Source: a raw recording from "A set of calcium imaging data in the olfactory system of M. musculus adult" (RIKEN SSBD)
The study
Two-photon calcium imaging in the olfactory system of living adult mice (sensory neuron cell bodies, their axon terminals in glomeruli, and mitral/tufted cells), comparing activity during nasal airflow (natural breathing, artificial sniffing or continuous flow) and during odors at several dilutions.

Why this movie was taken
It is one of a series of odor trials. The mouse is tracheotomized, with artificial sniffing at one cycle per 0.6 s (inferred). GCaMP3 (brighter when calcium rises) is in mitral/tufted cells, inferred to be dendrites in glomeruli. The odor is acetophenone 1:100 (inferred from the file label), given for 12 s; onset at about 55 s is inferred, not recorded. Both panels show the same 477 x 24 µm strip, 0.66 µm per pixel, enlarged 3x. Top: fluorescence in gray, fixed contrast. Bottom: dF/F against the mean of 48-53 s, 4 µm blur: black no change, red +30%, yellow +80%, white +150% or more, blue -25%, cyan -50%. There are 268 frames, 0.104 s apart, each the mean of 3 scans, covering 48.0-75.8 s of an 81 s recording. No motion or bleaching correction; detector offset not subtracted. No structures are labeled.

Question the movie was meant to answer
Does calcium in mitral/tufted cells change around the odor exposure and with the sniff cycle, and if so where, when and in which direction?

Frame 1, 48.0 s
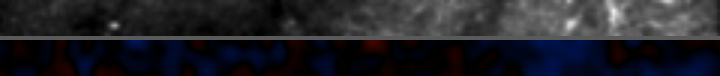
Mitral and tufted cells, the output neurons of the olfactory bulb, are resting here between odors while artificial sniffs still draw air through the nose. Each typically sends one apical dendrite into a single glomerulus, where its tuft receives glutamate from the axons of sensory neurons sharing one odorant receptor. Periglomerular and granule cells inhibit these outputs, so an odor can raise their calcium or lower it. Many sensory neurons also respond to airflow itself, as other work shows, so each 0.6 s sniff may drive a rhythm even in clean air. Acetophenone will test which glomeruli are excited, which are suppressed, and whether that rhythm changes.

GCaMP3 reveals dense, textured neuropil with a few bright processes at one end of the strip, probably dendritic tufts of one or more glomeruli, while the other end is dim apart from one small bright spot. Calcium is near its baseline mean throughout. The small scattered ups and downs in the dim tissue are probably photon noise, but a broader patch of the bright neuropil lies slightly below baseline as a unit. That could be the trough of a sniff-locked or spontaneous cycle shared by one glomerulus, though slight tissue movement could also produce it, and a single frame cannot decide.

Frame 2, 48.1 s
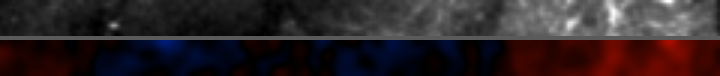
The mitral and tufted dendrites in the bright neuropil gain calcium together, within about 0.1 s and well before the inferred odor onset. Their GCaMP3 signal goes from slightly below baseline to roughly 5-15% above it. The rise stops abruptly where bright neuropil meets dimmer neuropil, and the dimmer side stays near or slightly below its mean. That edge is probably a glomerular border: tufts inside one glomerulus share sensory input and are coupled by gap junctions and spilled glutamate, so they can fire as a group while neighbors do not.

Airflow from an artificial sniff could supply the drive, with spikes and synaptic input opening calcium channels in the tufts. A spontaneous burst would look the same until the rise repeats every 0.6 s. The bright processes hold their positions, which argues against a sideways shift, though a small focus change remains possible. This supports reading the earlier dip as a trough. The faint rise at the far dim end is too weak to interpret.

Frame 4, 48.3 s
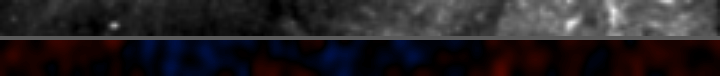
The mitral and tufted tufts in the bright glomerulus hold their raised calcium for about one more frame, then lose most of it together. GCaMP3 stays roughly 10% above baseline at 48.2 s and is only about 3% above it at 48.3 s. If this is a sniff-driven pulse, sensory input has probably paused between inhalations and periglomerular inhibition may help end the firing, while pumps and exchangers clear calcium from the dendrites.

The speed is demanding but not impossible for the sensor. GCaMP3 releases calcium with a half-time near 0.46 s at room temperature but, from its dissociation rate, near 0.13 s at 37 °C (PMC4630588), so a warm dendrite whose firing has paused could lose this much in about 0.1 s if its resting signal sits well below the mean. The processes keep their positions; a brief focus change stays possible. The neighboring neuropil stays near or slightly below baseline; its unsubtracted detector offset could hide small changes. Repetition every 0.6 s would link the pulse to sniffing, but would not exclude sniff-locked movement.

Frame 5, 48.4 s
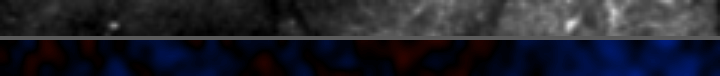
The mitral and tufted tufts in the bright glomerulus lose more calcium together, continuing the fall from their brief pulse. GCaMP3 goes from about 3% above its mean to roughly 5-7% below it across most of the glomerulus, with the change again ending near the border. This need not be inhibition below rest: the baseline averages several sniffs, so a rhythmic signal must spend part of each cycle under it. The tufts are probably in the quiet phase between inhalations, with sensory drive low and calcium being pumped out.

The neighboring neuropil drifts the other way, from slightly below to slightly above its mean in patches. That could be a glomerulus with different sniff timing, but it is close to noise. Opposite changes argue against a uniform brightness flicker, yet not against a focus change, which a single cycle cannot exclude. If sniffing sets the pace, the next rise should come near 48.7 s.

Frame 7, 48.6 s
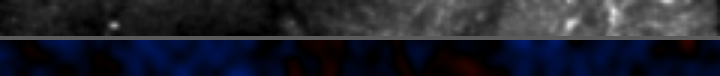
The mitral and tufted tufts in the bright glomerulus reach the low point of their cycle and begin to regain calcium, probably as the next sniff restores sensory input. GCaMP3 sinks further, to roughly 10-15% below its mean at 48.5 s, then climbs much of the way back by 48.6 s.

The glomerulus is now slightly below its mean and rising, much as it was at 48.0 s. That return after about 0.6 s fits a sniff-locked rhythm, though one cycle is thin evidence and sniff-locked focus movement would keep the same time. Tufts far from the border are back near their mean while those beside it still lag slightly; those near the border also fell later. This could be staggered input or two tuft groups, but the difference is small. The neighboring neuropil shows no matching trough, so the rhythm remains local.

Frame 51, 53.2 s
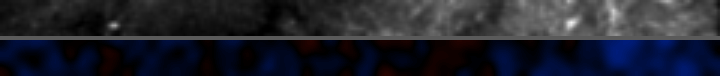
The mitral and tufted tufts in the bright glomerulus are still in the same resting rhythm, with no lasting gain or loss of calcium before the inferred odor onset. Their GCaMP3 signal dips roughly 10% below its mean at 52.7 s, rises to about 10% above it at 53.0 s, and is below it again by 53.2 s. That matches the first cycle in size, and the peaks, about 4.8 s apart, fit eight sniffs of 0.6 s. Such steady timing makes a spontaneous burst unlikely and favors airflow pacing.

Tufts near the border run about 0.03 s behind those farther away over these cycles, so the stagger noted earlier is probably real. It could reflect two tuft groups with different sensory timing or inhibition. Two faint rhythms also emerge across the cycles: the dim end swings about 3% in step with the bright glomerulus, and the neighboring neuropil swings about 1.5% in opposition to it. The dim-end tufts may therefore receive a little airflow drive too.

Sniff-locked focus movement looks less likely as the main cause of the bright rhythm. The whole glomerulus changes in one direction, roughly in proportion to its local brightness, and its sideways shift with the sniffs is under 0.05 µm. An axial shift is not fully excluded, especially for the neighbor's weak opposite swing.

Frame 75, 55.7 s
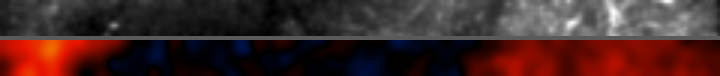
Acetophenone is probably now exciting mitral and tufted cells of a second glomerulus, at the formerly quiet dim end. Within about 0.1 s, GCaMP3 there jumps from near baseline to roughly 30-55% above it, revealing faint processes. The rise dwarfs the faint airflow rhythm of about 3% seen there earlier and fades out near the small bright spot, probably close to this glomerulus's edge. Sensory neurons carrying a suitable receptor may be releasing glutamate strongly enough to recruit its tufts together. Unsubtracted detector offset could understate the change.

The bright glomerulus also breaks rhythm. Its peak at 55.4 s came on schedule, but after falling to about baseline by 55.6 s it rises again to roughly 15% instead of sinking into the expected trough. Odor probably adds drive to, or advances, its airflow response, though one early pulse cannot separate these. The tissue between stays near baseline, arguing against an illumination change; local movement remains possible. Whether the rise persists will test the odor explanation.

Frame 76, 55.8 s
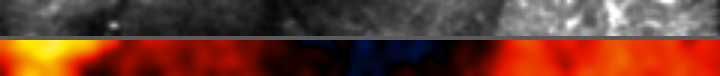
Acetophenone is probably driving mitral and tufted tufts harder with this first odor-laden sniff, as calcium keeps building in both responding glomeruli. In the dim-end glomerulus, GCaMP3 climbs from roughly 30-55% to about 70-100% above baseline, so sustained glutamate release and firing are probably still adding calcium faster than it is cleared.

The bright glomerulus goes from about 15% to 30-40%, well beyond its airflow peak of about 10% and during what should be the trough or early upswing of its cycle. This favors extra odor drive over a merely advanced airflow response. Its border stays sharp, and its processes hold their positions, making focus movement a poor explanation for the whole rise.

The last note's quiet middle tissue now divides: the part beyond the small bright spot gains roughly 10-20%, while the part beside the bright glomerulus stays at or slightly below baseline. The weak gain could be a third, less sensitive glomerulus or out-of-focus light from its strongly active neighbor.

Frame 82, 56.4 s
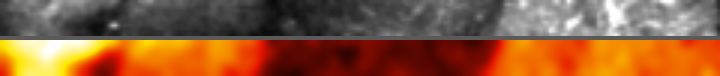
Acetophenone recruits a third group of mitral and tufted tufts, in the tissue beyond the small bright spot. GCaMP3 there climbs from roughly 15% to 50% above baseline by 55.9 s, peaks near 80% at 56.1-56.2 s, then eases to about 55%. The poorly responding wedge between it and the dim-end glomerulus makes my earlier out-of-focus-light alternative unlikely. This is probably a separate glomerulus, whose later rise could reflect weaker receptor affinity or stronger early inhibition.

The dim-end glomerulus builds to roughly 100-150%, with no deep trough, so calcium entry or slow GCaMP3 decay bridges the sniffs.

The bright glomerulus holds about 50% until 56.0 s, dips to 35-40% near 56.2 s, then recovers. That dip falls close to the expected trough, so the sniff rhythm probably persists on a raised level. Tissue beside it moves oppositely, from slightly below baseline to roughly 15-20% above before slipping back. This could be weak, late excitation, but the dip's timing leaves sniff-locked focus movement open.

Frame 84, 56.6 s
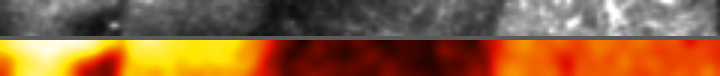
Mitral and tufted tufts in the third glomerulus, beyond the small bright spot, fire a second calcium pulse, probably driven by the next odor-laden sniff. Their GCaMP3 signal climbs from about 55% to 80-90% above baseline in 0.2 s, with the far edge lagging. It was rising at the same point one sniff earlier, near 55.9-56.0 s, so acetophenone seems to have given this group a sniff rhythm it lacked in clean air.

The bright glomerulus, near its expected peak, instead holds around 50% and then eases slightly. Because the third group again lags it, odor arrival alone cannot explain the delay. Weaker receptor drive, which takes longer to reach threshold, or early periglomerular inhibition remain likely causes. The dim-end glomerulus stays at roughly 100-150%, with entry and clearance near balance or the slow sensor smoothing its pulses.

Tissue beside the bright glomerulus eases from about 13% to 10%, too little to separate fading excitation from focus movement.

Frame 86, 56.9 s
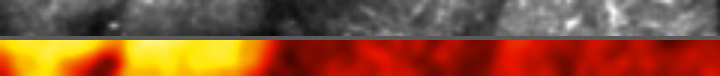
The mitral and tufted tufts of the bright glomerulus drop into the trough of their sniff cycle even with acetophenone present, probably because sensory input pauses between inhalations. GCaMP3 falls from about 45% above baseline to roughly 20-25% within 0.2 s, close to when the clean-air rhythm predicts a trough. It ends below the 35-40% of the previous trough, so inhibition or adaptation may be trimming the first odor response, though one cycle cannot show a trend.

Tissue beside it again moves oppositely, from about 10% to 15-25%, brightest along fine processes. This second antiphase rise makes a sniff-locked cause likely: late excitation of another tuft group, or a focus change that brings these processes in while dimming the neighbor.

The dim-end glomerulus eases from about 100-140% to 80-110%, so its plateau does carry some sniff modulation. The third group holds at 80-90%, still near its peak, which preserves its lag.

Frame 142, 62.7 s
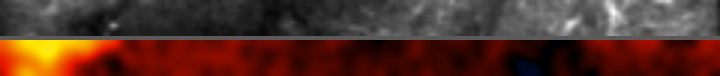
The third group of mitral and tufted tufts has lost most of its odor response while the dim-end glomerulus keeps responding, although acetophenone should still be flowing. GCaMP3 pulses in the third group shrink from 80-90% to below 30% by about 60 s and now stay at 10-20%, while the dim-end glomerulus still cycles between roughly 45% and 80-100%. Such selective loss argues against bleaching or a general failure of activity. Receptor adaptation is a good candidate, since habituation to prolonged odor was traced to reduced peripheral input in other mice (PMC4585128). Presynaptic or local inhibition could add to it.

The bright glomerulus now splits into two behaviors. Tufts near its border swing from about 5% below baseline to 15% above, close to their clean-air range, while those farther away swing from near baseline to almost 30%. This strengthens the earlier idea of two tuft groups, perhaps even two glomeruli. The sniff rhythm survives as the added odor drive fades, but peaks in both parts now come about 0.08 s earlier in the cycle than in clean air. Odor input has probably shifted when these tufts fire, and not only how much. Tissue beside the border still moves oppositely, but weakly, so focus movement remains possible there.

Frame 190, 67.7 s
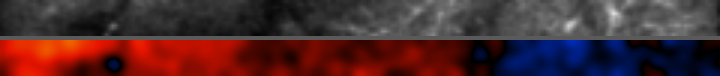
Acetophenone's effects are still selective near the inferred odor end (about 67 s): the dim-end glomerulus keeps responding, while the bright one is nearly back to its airflow rhythm. GCaMP3 in the dim-end tufts swings from about 40-50% to 75-95% above baseline, only slightly less than 5 s ago, so sensory input there has adapted little. In the bright glomerulus, tufts far from the border still peak near 25%, but their trough now sinks to about 5% below baseline; those beside the border swing from about 10% below to 10% above, as in clean air. Most of the sustained odor drive has probably gone.

Third-group tufts hold only about 10-20%, highest when the other two are lowest, which fits their earlier lag and suggests delayed input or early inhibition. Tissue beside the border follows the same antiphase, but its fine processes look sharper at those moments, so sniff-locked focus movement probably contributes there.

The small bright spot stays slightly below baseline, suggesting slow drift or bleaching. In the last frames dim-end calcium slips to about 30-40%, just under its usual trough; odor offset is not yet distinguishable from an ordinary trough.

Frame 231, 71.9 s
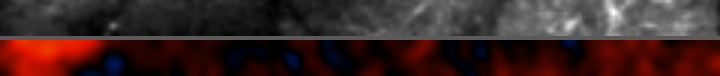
The odor response breaks off and then partly returns. Dim-end tufts miss a whole calcium pulse: GCaMP3 falls from about 70% at 67.2 s to under 10% near 68.3 s, then sniff-paced pulses resume, first to about 40% and then 50-60%, with troughs near 30% now. This renewed drive cannot be a slow calcium tail. The odor valve probably closed about 12 s after onset, and leftover acetophenone in the nose or tubing may then reach sensitive sensory neurons again. Inhibition at odor offset could also silence one pulse.

The bright glomerulus keeps its rhythm through the gap, peaking near 18% at 67.8 s, so sniffing airflow did not stop. The third group does the opposite of the dim end, climbing to almost 30% at 67.9 s, about twice its recent pulses. That may be an offset response or release from inhibition; offset-excited neurons around glomeruli are known from other work (PMC3578271). It then fades and stays within about 10% of baseline by the latest sniff.

The bright glomerulus now swings harder than before the odor, from about 5% below baseline to 25-30% above. Tufts near its border have rejoined the rest, so their weak response during odor was probably a reversible suppression, which makes the two-glomeruli idea less likely. Release from inhibition or residual odor could explain the stronger airflow response.

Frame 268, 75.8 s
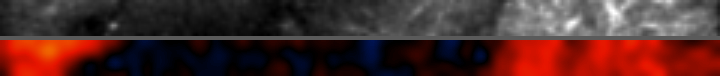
The odor response is probably still draining away about 8 s after its apparent end, but the two active glomeruli are recovering differently. The dim-end mitral and tufted tufts now cycle between roughly 15-25% and 35-50% above baseline, down from 30% and 55-75%, as expected if each sniff carries less leftover acetophenone to their sensitive inputs.

The bright glomerulus has not calmed in step: its tufts still peak near 30%, against about 10% before odor, and their trough now stops near baseline instead of 10% below. Lasting release from inhibition or rebound excitability could explain this better than residual odor alone. Its rise from trough to about 25% within 0.1 s is quick for GCaMP3, but the whole glomerulus brightens together with no sideways shift, so focus movement is at most a minor contributor.

Third-group tufts stay at or slightly below baseline. Their late, antiphase pulses are gone, and weak suppression cannot be separated from slow drift.

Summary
Mitral and tufted tufts in each glomerulus share sensory input, so their calcium rises and falls together. In clean air, the bright glomerulus followed the 0.6 s sniffs, swinging from about 10-13% below its mean to 8-10% above. The dim end showed the same rhythm faintly, at about 3%.

From about 55.7 s, acetophenone raised the dim-end glomerulus to 100-150% and the bright one to about 50%. A third group followed, reaching 80-90% by 56.7 s, then lost most of its response within about 4 s. The bright glomerulus sank toward its airflow rhythm, with peaks about 0.08 s earlier in each cycle and weaker tufts near its border. The dim-end tufts kept cycling.

About 12 s after onset, dim-end calcium fell from about 70% to under 10% between 67.2 and 68.3 s, while the third group briefly rose to almost 30%. Sniff-paced dim-end pulses then resumed and weakened slowly. The later activity is therefore renewed drive, not just a calcium tail. At 75.8 s both the dim-end and bright glomeruli remained active.

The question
Calcium rises in the dim-end and bright glomeruli from 55.7 s and in the third group from 55.8-55.9 s, while the tissue between responds weakly. The dim-end collapse near 68.3 s supports odor ending shortly before, though no valve signal confirms it. Three other acetophenone trials with matching glomeruli repeat these events, with the dim-end minimum always about 12.5 s after onset.

Sniff locking is well supported: the bright glomerulus repeats every 0.6 s throughout, and the dim end pulses in near step. No airflow trace was recorded. Focus movement is unlikely to explain the bright rhythm, because the whole glomerulus changes in proportion to its brightness with almost no sideways shift. It may contribute to the weak antiphase changes beside the border. Below-baseline suppression is unresolved: small dips could be movement or drift. A single odor cannot establish specificity.

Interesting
1. Dim-end tufts lost about one sniff's response near 68 s, then resumed, while the third group rose. The bright glomerulus kept its rhythm, so sniffing did not stop. Valve switching may have briefly cleared the odor before leftover odor arrived, or offset inhibition may have silenced the dim end and released the third group. The event repeats across trials; its cause is uncertain. Record airflow and odor concentration, switch between clean-air lines, and image sensory terminals.

2. The third group pulsed about 0.3 s behind its neighbors, nearly in antiphase, and faded within about 4 s. Weak receptor drive, receptor adaptation or strong early inhibition could produce this. I am confident of the lag, less so of its cause. Vary concentration while imaging sensory terminals and tufts, then block GABA receptors locally.

3. The bright glomerulus responded about three times more strongly to sniffs after odor (peaks near 30%, against about 10%), and its border tufts, weak late in the odor, rejoined the rest. The other trials show the same, yet each begins with the small clean-air rhythm, so the change reverses. Odor may recruit local inhibition whose release enhances airflow responses. I hold this moderately, since residual odor remains possible. Repeat with longer washout, a calcium-insensitive reference label and sparse labeling of single cells.

